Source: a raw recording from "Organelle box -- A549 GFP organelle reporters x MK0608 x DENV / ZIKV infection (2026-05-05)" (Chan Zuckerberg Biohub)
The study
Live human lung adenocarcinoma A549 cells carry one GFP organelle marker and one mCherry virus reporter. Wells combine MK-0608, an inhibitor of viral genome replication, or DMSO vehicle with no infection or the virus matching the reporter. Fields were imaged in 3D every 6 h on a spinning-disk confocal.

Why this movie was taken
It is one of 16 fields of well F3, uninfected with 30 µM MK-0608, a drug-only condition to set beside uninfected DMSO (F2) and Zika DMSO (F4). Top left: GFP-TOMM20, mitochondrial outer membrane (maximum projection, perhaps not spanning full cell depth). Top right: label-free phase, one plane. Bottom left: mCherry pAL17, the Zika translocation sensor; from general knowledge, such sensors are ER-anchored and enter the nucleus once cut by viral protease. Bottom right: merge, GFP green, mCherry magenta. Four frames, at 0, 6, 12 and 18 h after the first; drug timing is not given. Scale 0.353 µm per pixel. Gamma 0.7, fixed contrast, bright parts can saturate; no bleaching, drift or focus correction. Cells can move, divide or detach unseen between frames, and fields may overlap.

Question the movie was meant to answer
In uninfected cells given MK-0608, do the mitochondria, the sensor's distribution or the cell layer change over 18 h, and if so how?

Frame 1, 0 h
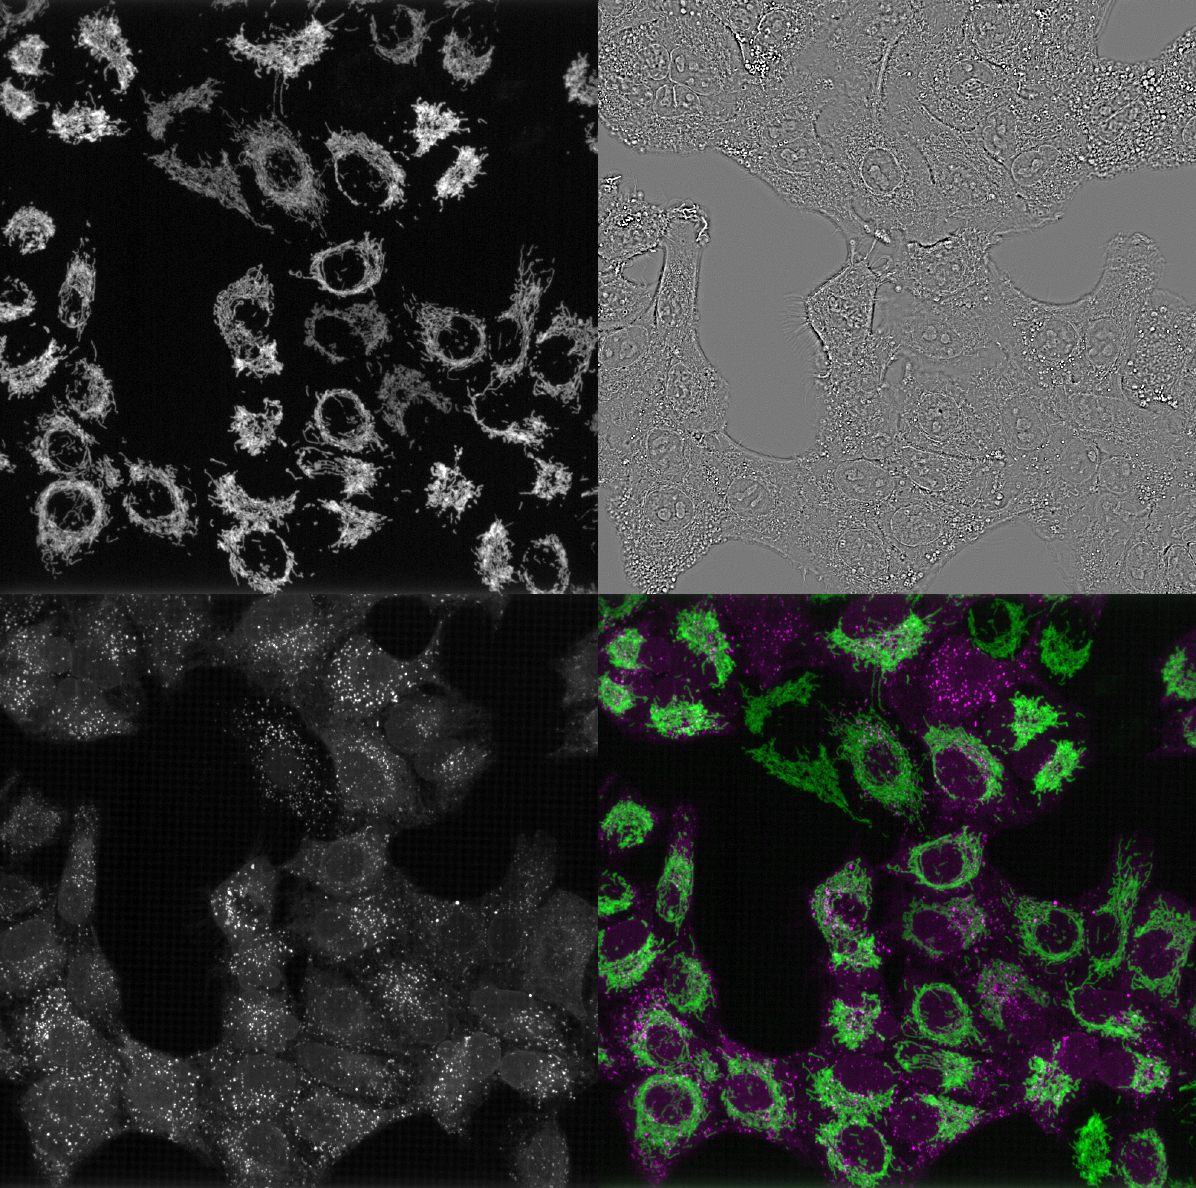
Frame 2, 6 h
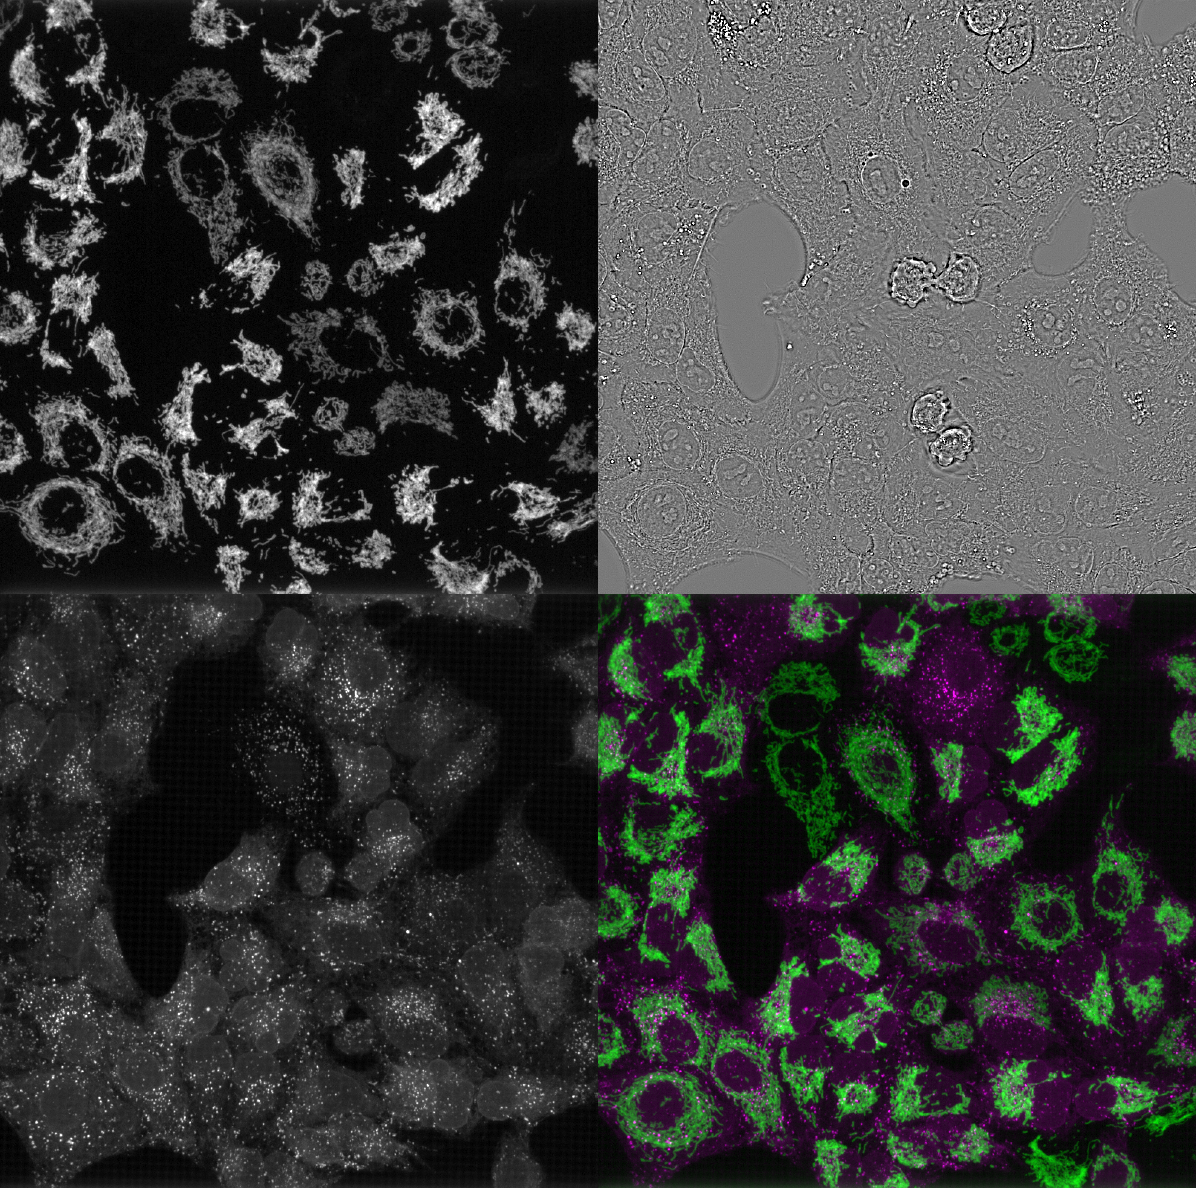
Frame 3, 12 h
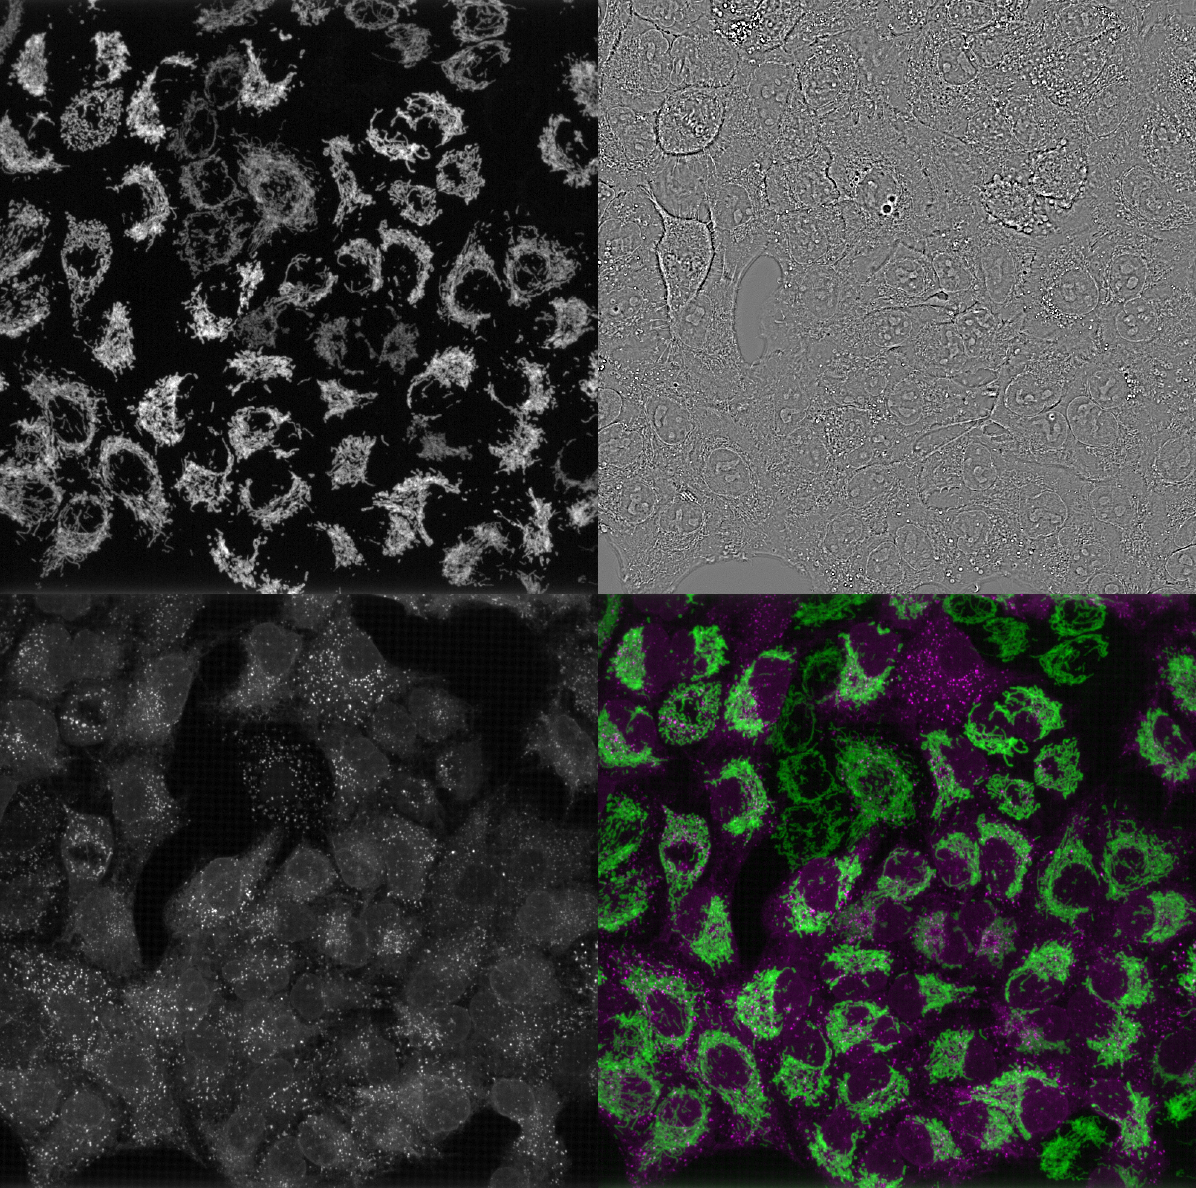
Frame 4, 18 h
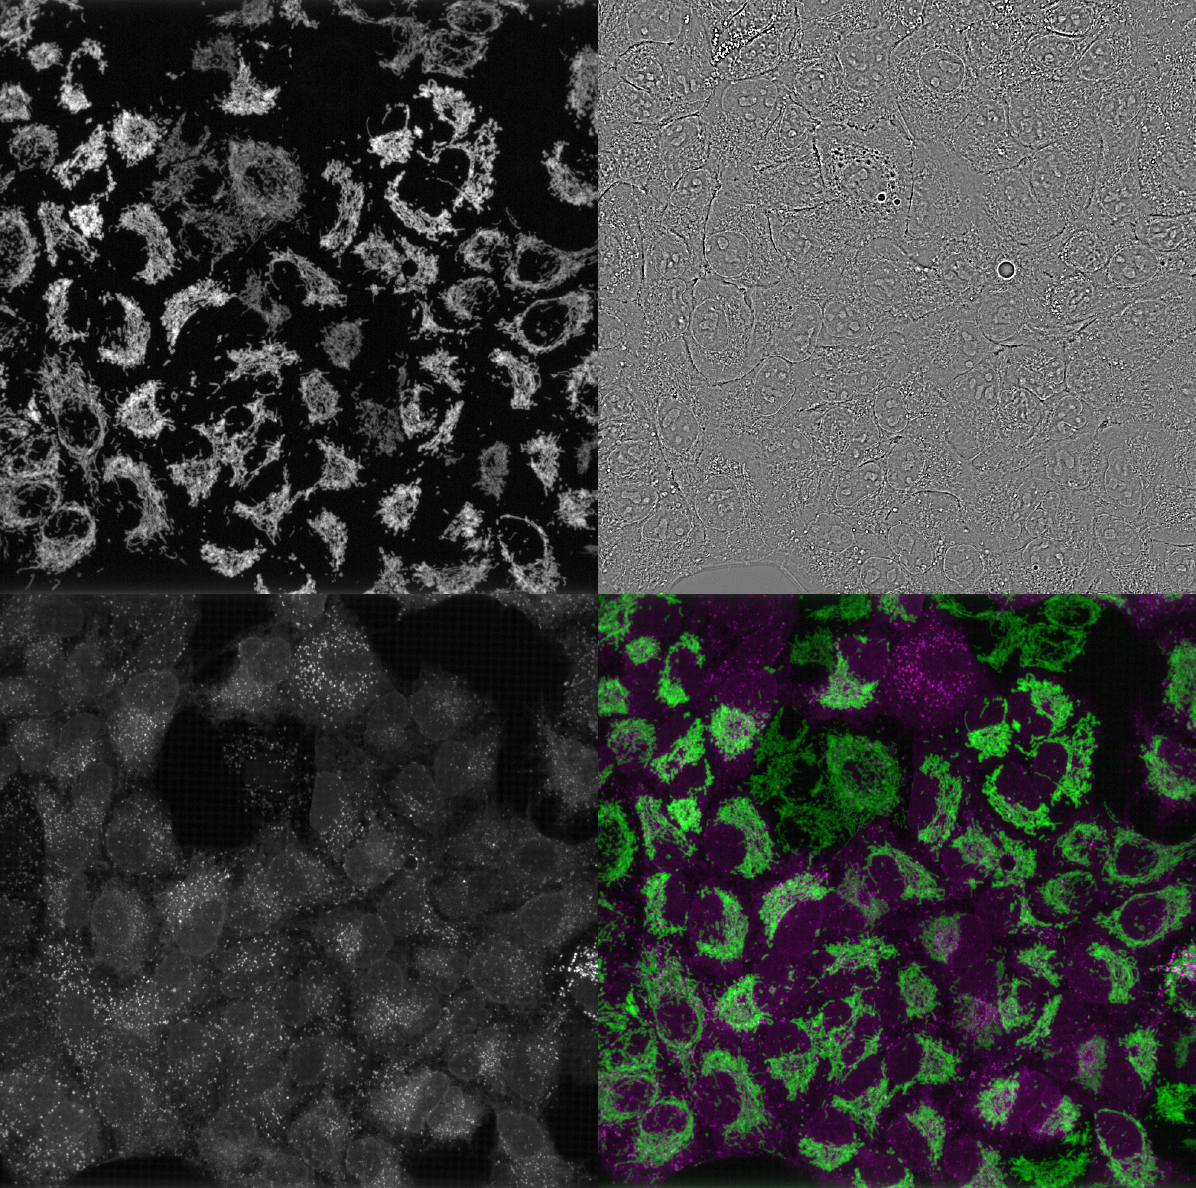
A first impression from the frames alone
An uninfected cell has a high nuclear-to-cytoplasmic sensor ratio with bright puncta and almost no cytoplasmic haze. Seen: puncta gather around the nucleus while the cytoplasm is nearly dark. The notes measured the nucleus at about four to six times the cytoplasm, close to the ratio in infected nuclei but much dimmer. Established: there is no viral protease in this well, and mCherry can persist in lysosomes. Inference: the cell may have stopped making sensor and retained lysosomal mCherry plus a freed nuclear fragment, or the signal may be autofluorescence. In either case a ratio-only infection call would give a false positive.

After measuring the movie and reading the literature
One uninfected cell keeps fading leftover sensor
In one uninfected cell the Zika sensor is nearly absent from the cytoplasm while a faint nuclear glow remains and halves over 18 hours, which looks like a cell that has stopped making the sensor; its high nucleus-to-cytoplasm ratio comes from an empty cytoplasm, not from an extra-bright nucleus.

What could not be tested comes first: single z planes, parental A549, lysosome staining, reporter transcript, the size of the nuclear protein, and a bleaching control. All claims concern one cell.

An A549 cell carrying the Zika sensor normally shows mCherry haze in the cytoplasm, a nucleus about equally bright, and puncta. One large cell in this uninfected, MK-0608-treated field differs in 4 of 4 frames: its cytoplasm is almost at background, its nucleus faint but distinct, and puncta surround it. Bleed-through, saturation and display scaling do not explain it: sensor-negative neighbours with similarly dim TOMM20-GFP show no GFP-mCherry correlation and nuclei at or near background.

The ratio is high because the cytoplasm is missing. It is 2.6-2.8 if puncta count as cytoplasm and unstable above 15 if only haze counts, so 'four to six' is one choice in a wide range. The nucleus starts at the dim end of normal, with 5 of 57 nucleus-like sites dimmer, and ends dimmest, with 0 of 90. Strongly translocated infected nuclei reach 120-260, so 'much dimmer than infected' holds and 'close to the infected ratio' holds only loosely.

The nucleus also fades: 39, 31, 24, 18. The apparent half-life is 15-22 h, depending on background and statistic. Its diameter barely changes. Nucleus-like sites in the same field change by +5%, and in four other uninfected fields by -17% to +2%. Infection would brighten the nucleus, as in F4_10. The simplest reading is that the cell no longer makes sensor and its leftovers are being lost. That is inference. Against it, puncta dim in all five uninfected movies and two fields lose 16-17%, so bleaching or focus contributes, and synthesis could hide more in expressing cells. A low expresser that bleaches is not excluded.

The display chain matters. A projection, or a thick nucleus under a thin cytoplasm, would inflate the ratio, and 8-bit compressed video leaves the haze near its floor. Neither readily produces the fading, or so large a difference from neighbours.

By eye, 0 of 4 other uninfected fields hold such a cell. Nothing links it to the drug, and my ratio search was too unspecific to give a rate.

The parts are known: mCherry persists in lysosomes and reaches nuclei without viral protease. The nearest reporter paper uses clonal, drug-selected A549 cells and describes no such cell in the passages I read. There is no source paper.

Practical point, from one cell: a ratio-only call can flag a cell low in reporter. Requiring nuclear brightness above an uninfected range, or rising with time, would exclude it. An mCherry blot, parental cells, LAMP1 staining and a synthesis-block chase at varied exposure would decide.

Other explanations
(1) Stable very low expresser with a different nucleus/cytoplasm balance, with bleaching causing the fall (about 15%). For: shared puncta dimming and 16-17% site dimming in two fields. Against: same-field sites do not dim (+5%), though synthesis may mask bleaching. Not excluded.
(2) Autofluorescence in a large flat cell (about 8%). For: puncta and vacuole-like bodies in phase from 6 h. Against: diffuse nuclear signal that halves; sensor-negative neighbours' nuclei at or near background in 5 of 5 usable sites, though those are different cells. It may contribute to the puncta. Parental cells not available.
(3) Uptake of debris from expressing neighbours (about 3%): could give puncta, not readily nuclear haze.
(4) Infection or viral protease (<2%): 1 of 1 such cell fades and is not brighter than normal; infected sites in F4_10 brighten.
(5) GFP bleed-through, saturation, display scaling: tested, not the cause.
(6) Projection or thickness: a thick nucleus beneath a thin, spread cytoplasm inflates the ratio, and a projection would do so further. Part of the ratio may come from this. It does not explain near-background perinuclear haze when other cells have a ratio near 1, nor the fading, but without z planes it stays partly open.
MK-0608 as cause: unsupported; 1 cell, no drug-DMSO difference can be drawn.

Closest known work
NEAREST: PMC5850402 (opened as passages): Zika NS4B-NS5-NLS-GFP reporter in A549. Same cell line and reporter class; nuclear:total GFP scoring; mock cells show no translocation; single-cell clones kept in puromycin. No reporter-losing cell or residual nuclear pool in the passages returned. What is left as new is a single example of a cell apparently losing a sensor of this class, with its nuclear fading timed.
PMC9640912 (opened as passages): FlavER; normalises nuclear reporter to ER signal in the same region because of non-specific nuclear signal; mock flat. Same concern, no such cell in the passages returned.
PMC3931630 (opened as passages): mCherry released from a fusion inside lysosomes stays fluorescent there; cites Katayama 2008 (not read). Likely account of the puncta; different protein.
PMC13399571 (opened as passages): mCherry without an NLS enters nuclei in HeLa and HepG2 and appears in autophagic and lysosomal granules. Protease-free nuclear signal; no switch-off.
PMC12193387 (opened as passages): mCherry half-life 32-51 days in flies, against 15-22 h apparent here; different organism and construct, and evidence against reading our value as plain mCherry decay.

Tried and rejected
Automated high-ratio search, two versions. Version 1 gave ratios of 20-80 at cell edges because the ring fell on empty background; rejected. Version 2 finds infected nuclei (F4_10: 1, 8, 18, 23 sites over ratio 2 at 0-18 h) and the target (rank 3, 2, 1, 1; ratio 2.0-2.4), but uninfected wells also give 1-7 sites over 2 per frame, with top hits mostly rounded cells, puncta clusters and processes; no false-positive rate can be given. On this measure the target sits at the low end of infected cells (top 11).
Puncta decay as evidence of shut-off: rejected as specific.
'Target nucleus is below all normal nuclei': narrowed. At 0 h, 5 of 57 sites were dimmer.
An exact 16 h half-life: widened to 15-22 h.
GFP bleed-through: absent. One site there (frame 3, 203,168) lay on mitochondria and was dropped.
Fraction of TOMM20 pixels over dark mCherry: includes dim edges, not used to count non-expressers.

